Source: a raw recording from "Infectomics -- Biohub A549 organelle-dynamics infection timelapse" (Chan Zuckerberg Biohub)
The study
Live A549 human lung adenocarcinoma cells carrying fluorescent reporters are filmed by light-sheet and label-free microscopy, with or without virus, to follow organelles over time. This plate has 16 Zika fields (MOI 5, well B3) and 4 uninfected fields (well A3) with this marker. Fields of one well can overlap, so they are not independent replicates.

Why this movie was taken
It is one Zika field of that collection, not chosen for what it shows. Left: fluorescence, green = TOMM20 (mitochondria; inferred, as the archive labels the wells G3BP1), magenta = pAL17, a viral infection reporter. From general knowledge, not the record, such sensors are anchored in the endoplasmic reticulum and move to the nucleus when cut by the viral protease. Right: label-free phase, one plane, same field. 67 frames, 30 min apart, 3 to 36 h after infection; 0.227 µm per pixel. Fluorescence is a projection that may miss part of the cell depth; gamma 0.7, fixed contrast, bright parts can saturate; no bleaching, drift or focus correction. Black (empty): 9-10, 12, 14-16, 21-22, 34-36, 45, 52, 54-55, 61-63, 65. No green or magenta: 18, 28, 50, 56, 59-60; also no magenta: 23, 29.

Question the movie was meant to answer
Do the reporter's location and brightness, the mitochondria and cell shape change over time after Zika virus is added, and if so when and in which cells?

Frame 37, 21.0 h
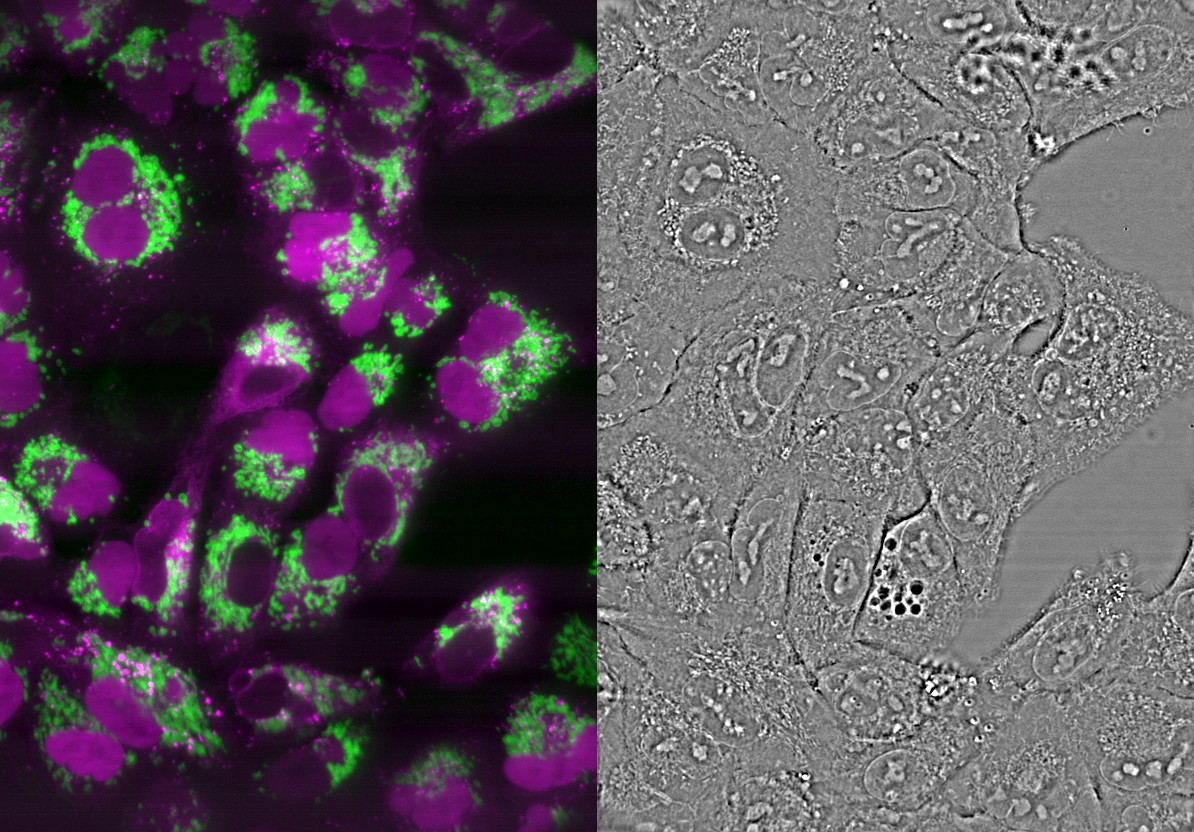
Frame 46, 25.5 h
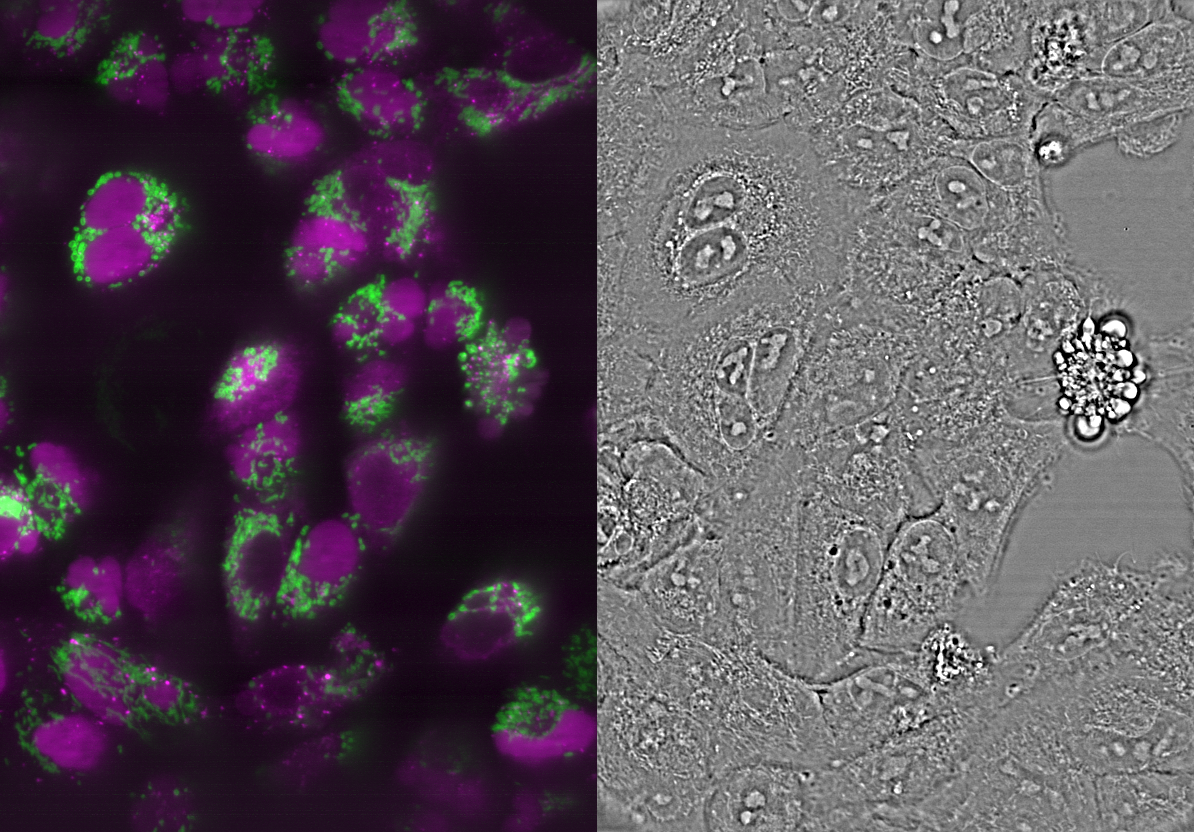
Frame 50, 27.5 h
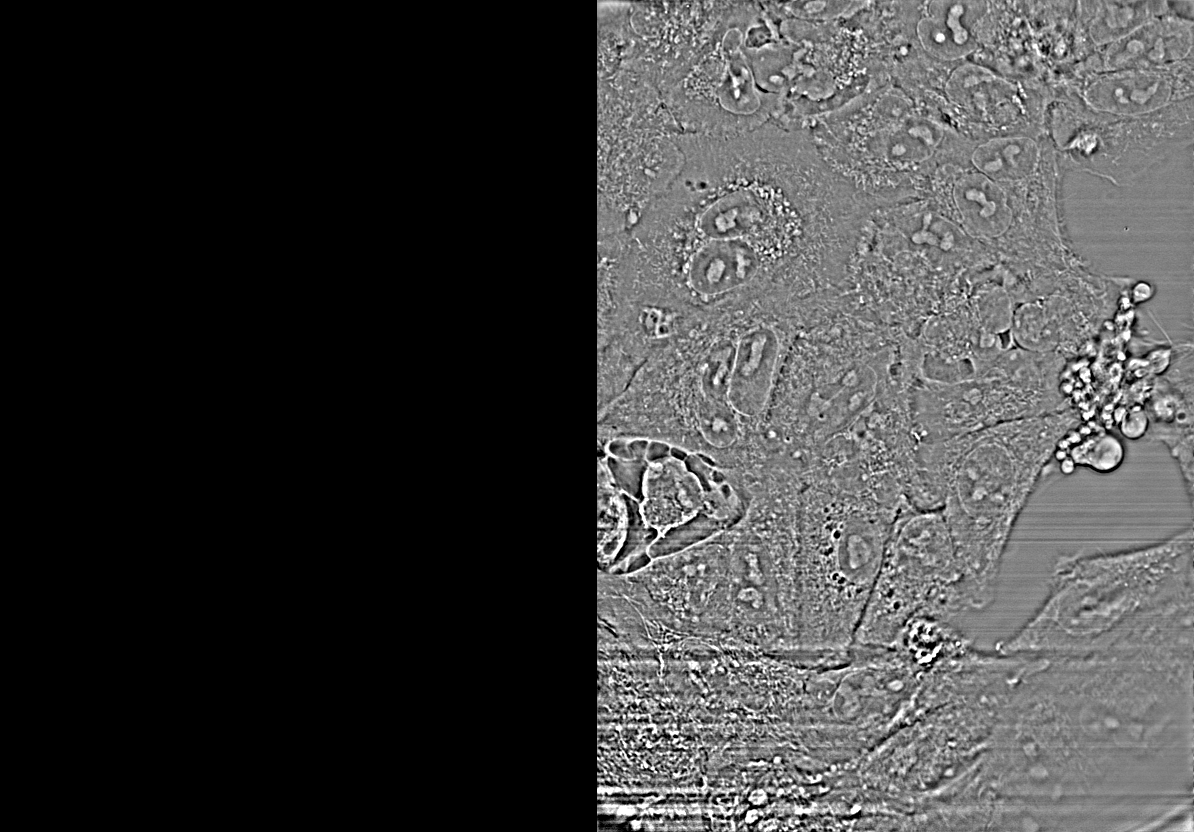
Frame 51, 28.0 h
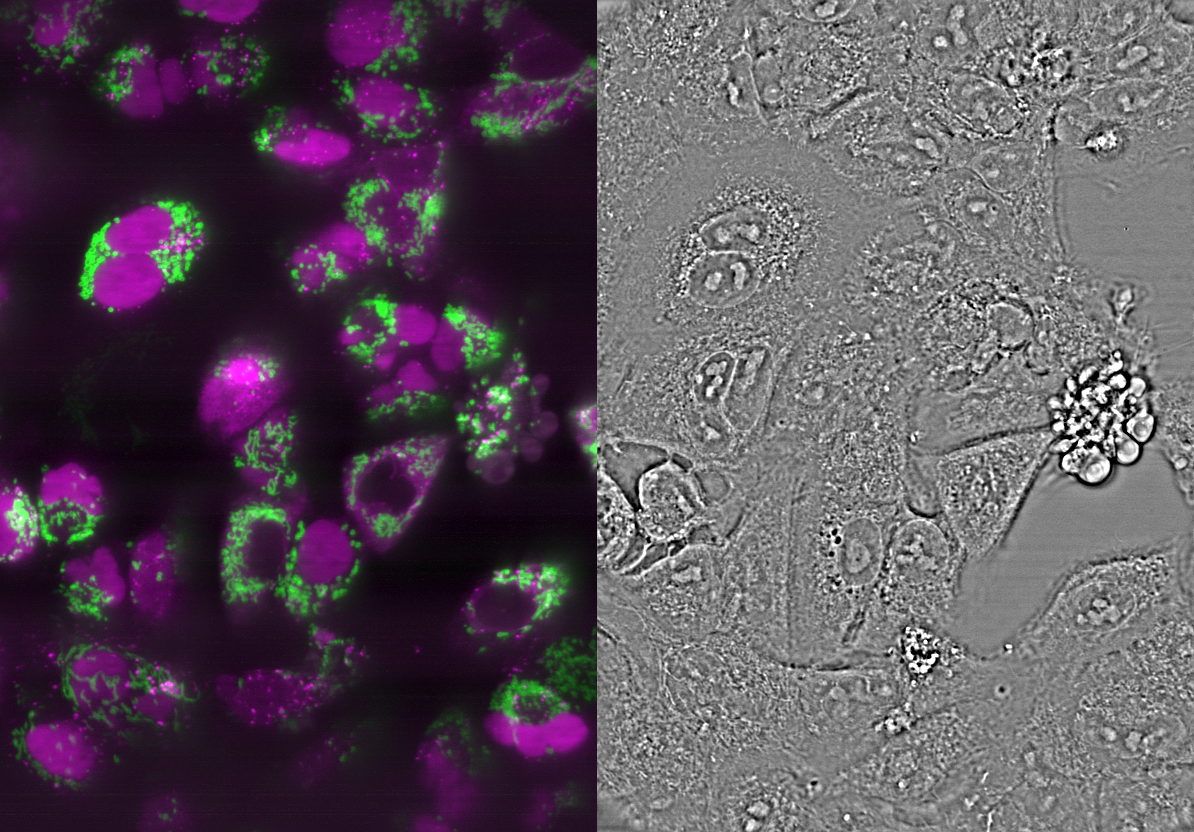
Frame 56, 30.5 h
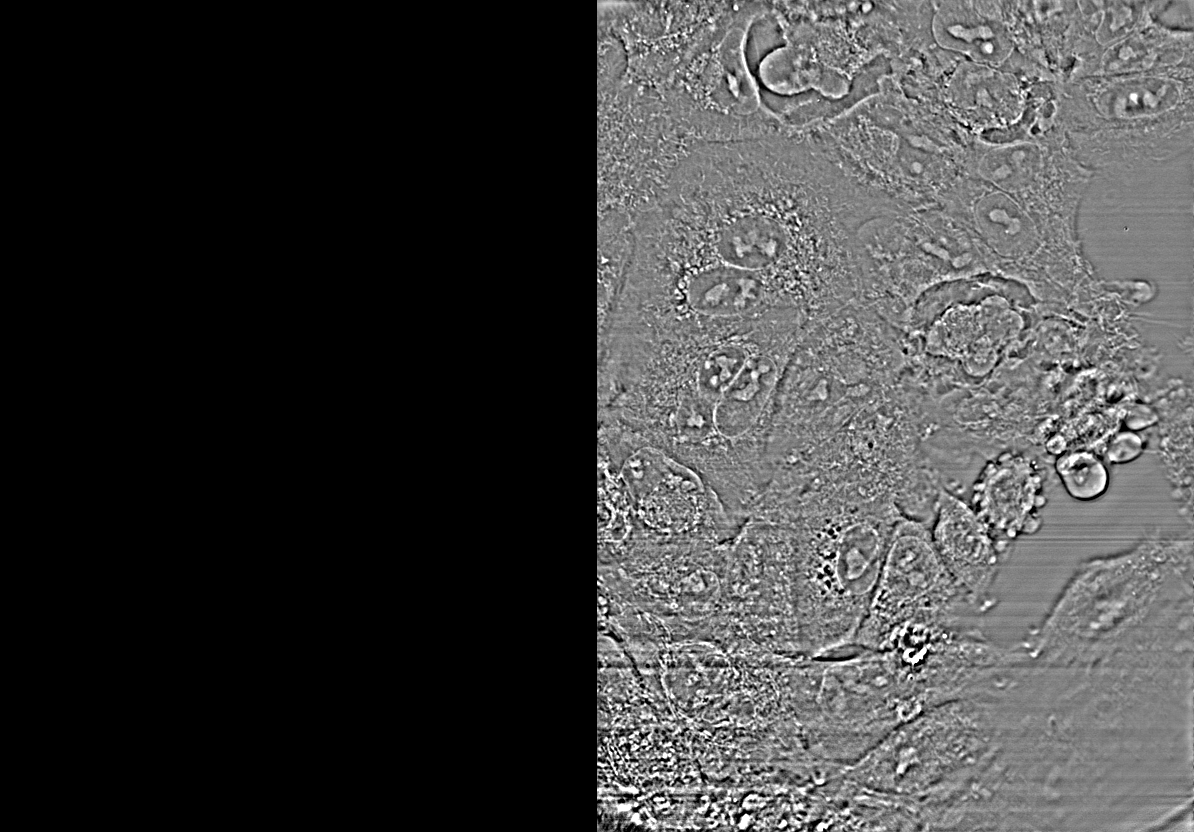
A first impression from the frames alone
Nuclei become multilobed mainly after division, while a filled undivided cell keeps oval nuclei. Frames: the three cells rounded at 19 h are followed by flat daughters at 21 h, several already lobed. By 36 h the central cell has several rounded lobes. The left binucleate cell reaches a higher nuclear-to-cytoplasmic ratio than earlier, yet its nuclei remain oval. Known: faulty chromosome segregation or envelope reassembly can give lobed nuclei. Inference: viral protein made before mitosis may disturb reassembly, so damage would depend on division as well as viral load.

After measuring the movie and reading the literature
Lobed nuclei after division in Zika-exposed cells
In one Zika field 8 of 10 measured nuclei from cells that divided were lobed while a filled two-nucleus cell kept smooth ones, but pooled over three fields divided and undivided nuclei did not differ (10 of 27 against 3 of 8), and a few uninfected daughters were lobed too.

The claim needs four tests: shape in divided against undivided filled nuclei, the same in uninfected daughters, matching for reporter level, and a block of mitosis. Only the first was measured, and it came out against the claim. Pooled over three Zika fields, solidity at frame 67 is below 0.90 in 10 of 27 divided and 3 of 8 undivided filled nuclei (p=0.86). On this measure the first reader's refuting condition, equal lobing in undivided filled cells, is met, although 8 undivided nuclei is too few to exclude a moderate effect. The uninfected comparison was by eye only; the other two were not done.

What is seen in the main movie is real. Two filled cells with oval nuclei at frames 30-31 round up by frame 33, and their daughters are multilobed at frames 37-39. A third cell's daughters start nearly smooth and become lobed over about 14 h. Of the nuclei scored as divided in this field 8 of 10 are below 0.90. The left binucleate cell does not divide and its nuclei look oval, as do 5 of 6 undivided nuclei here by eye. The sixth bends to 0.80, with an uncertain history before frame 11.

Other fields do not repeat the contrast. Divided nuclei below 0.90 are 2 of 11 in field_B_3_001000 and 0 of 6 in field_B_3_000002, where both measured undivided nuclei are at 0.85. One nucleus in the main field was deeply invaginated before it divided. In the uninfected fields 4 of 40 followed targets show a lobed, indented or fragmented nucleus after division; the number of divisions was not counted.

A distinction may survive: undivided nuclei bend smoothly, whereas three or more concavities occur in 5 of 27 divided and 0 of 8 undivided nuclei. This is suggestive only. Viral cause, envelope reassembly and missegregation are untested.

Could the data handling make it? The projection can overlap lobes or neighbours and can hide lobes stacked in depth, and smoothing with a 7-pixel opening erases narrow clefts. Merged contours affect several values, in both directions. Persistent knobs in many frames are unlikely to be artefact. The gap at frames 34-36 hides exactly when the central daughters became lobed. Selecting one field and one large binucleate comparator probably made the contrast look general.

The nearest paper opened, PMC13327547, shows lobulation after mitosis for progerin; PMC5303270 shows Zika-induced multipolar spindles. A tracked test in Zika-infected cells was not found in few searches, but this movie set does not supply a positive one.

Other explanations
1. Viral protein made before mitosis disturbs envelope reassembly (first reader), 15%. For: the main-field contrast; knobs within 2 h of division in the central daughters; the daughters of one division of a reporter-negative cell near frame 17 look smooth and stay unfilled (by eye). Against: the pooled test (10/27 vs 3/8); field_B_3_000002, 0 of 6; in field_B_3_001000 ids 7 and 12, whose mother was filled before dividing at frames 31-33, stay at 0.95 and 0.97; delayed lobing in the left daughters.
2. Ordinary A549 mis-segregation and nuclear folding made visible by the fill, 20%. For: 4 of the 40 uninfected targets followed show a lobed, indented or fragmented nucleus after a division (field_A_3_001000 id 1; field_A_3_000001 ids 2, 15, 19); id 16 there is folded with no division noted. The number of uninfected divisions was not counted, so this is not a rate. Against: most uninfected daughters that could be seen look smooth; three-knob nuclei look commoner in Zika fields, by eye only.
3. Imaging or contour artefact, 5%: see the report. Persistence of the knobs over many frames speaks against it.
Selection also matters: the comparison cell is one large binucleate cell, differing in size, probably ploidy, and spreading.

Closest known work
PMC13327547 (opened), nearest: in U2OS cells expressing progerin, marked nuclear lobulation appears after mitosis and envelope reassembly, with only a modest rise in arrested cells. Same form of claim; differs in cause, cell type, and in having an arrest control. What would be left as new is the same dependence in Zika infection, which my pooled count does not show.
PMC5303270 (opened): Zika causes supernumerary centriolar foci and multipolar spindles in HeLa and CHME-5, not RPE-1, and the authors expect aneuploid daughters. Same virus and mitosis link; differs in immunofluorescence of spindles rather than tracked daughter nuclei.
PMC10754076 (opened): Zika compartments converge beside the nucleus; the passages read do not describe nuclear indentation.
PMC10766649 (opened): SUN2 and cytoskeleton in flavivirus infection; the searched passages had nothing on nuclear shape.
PMC5180086 (not opened; opening only): Zika causes mitosis abnormalities in neural progenitors.
PMC7354628 (not opened; opening only): dengue and Zika alter nucleoporins including Nup153, with evidence for NS2B3 cleavage.

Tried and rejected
Global-threshold segmentation merged nuclei with puncta and neighbours. Local segmentation still merged several; the first comparison over all contours (34 divided, median 0.92; 15 undivided, 0.86; p=0.25) ran opposite to the finding but included bad contours. 35 nuclei were then kept by eye, after their values were known, which is a possible bias. Dropped undivided nuclei include oval-looking ones (main 13 and 19, field_B_3_001000 10, field_B_3_000002 18) and bent ones (field_B_3_000002 6, 8), so only 8 remained. Some kept contours still touch the image edge or a neighbour. Ten further nuclei had no certain history and were left out. Solidity does not separate beans from knobs; concavity counts are noise-sensitive. Template back-tracking drifted for several targets, which were excluded. Not done: matched solidity in uninfected daughters (the reporter does not fill them), matching for nuclear reporter level, blinded scoring. Not possible with these data: DNA or lamin label, block of mitotic entry.

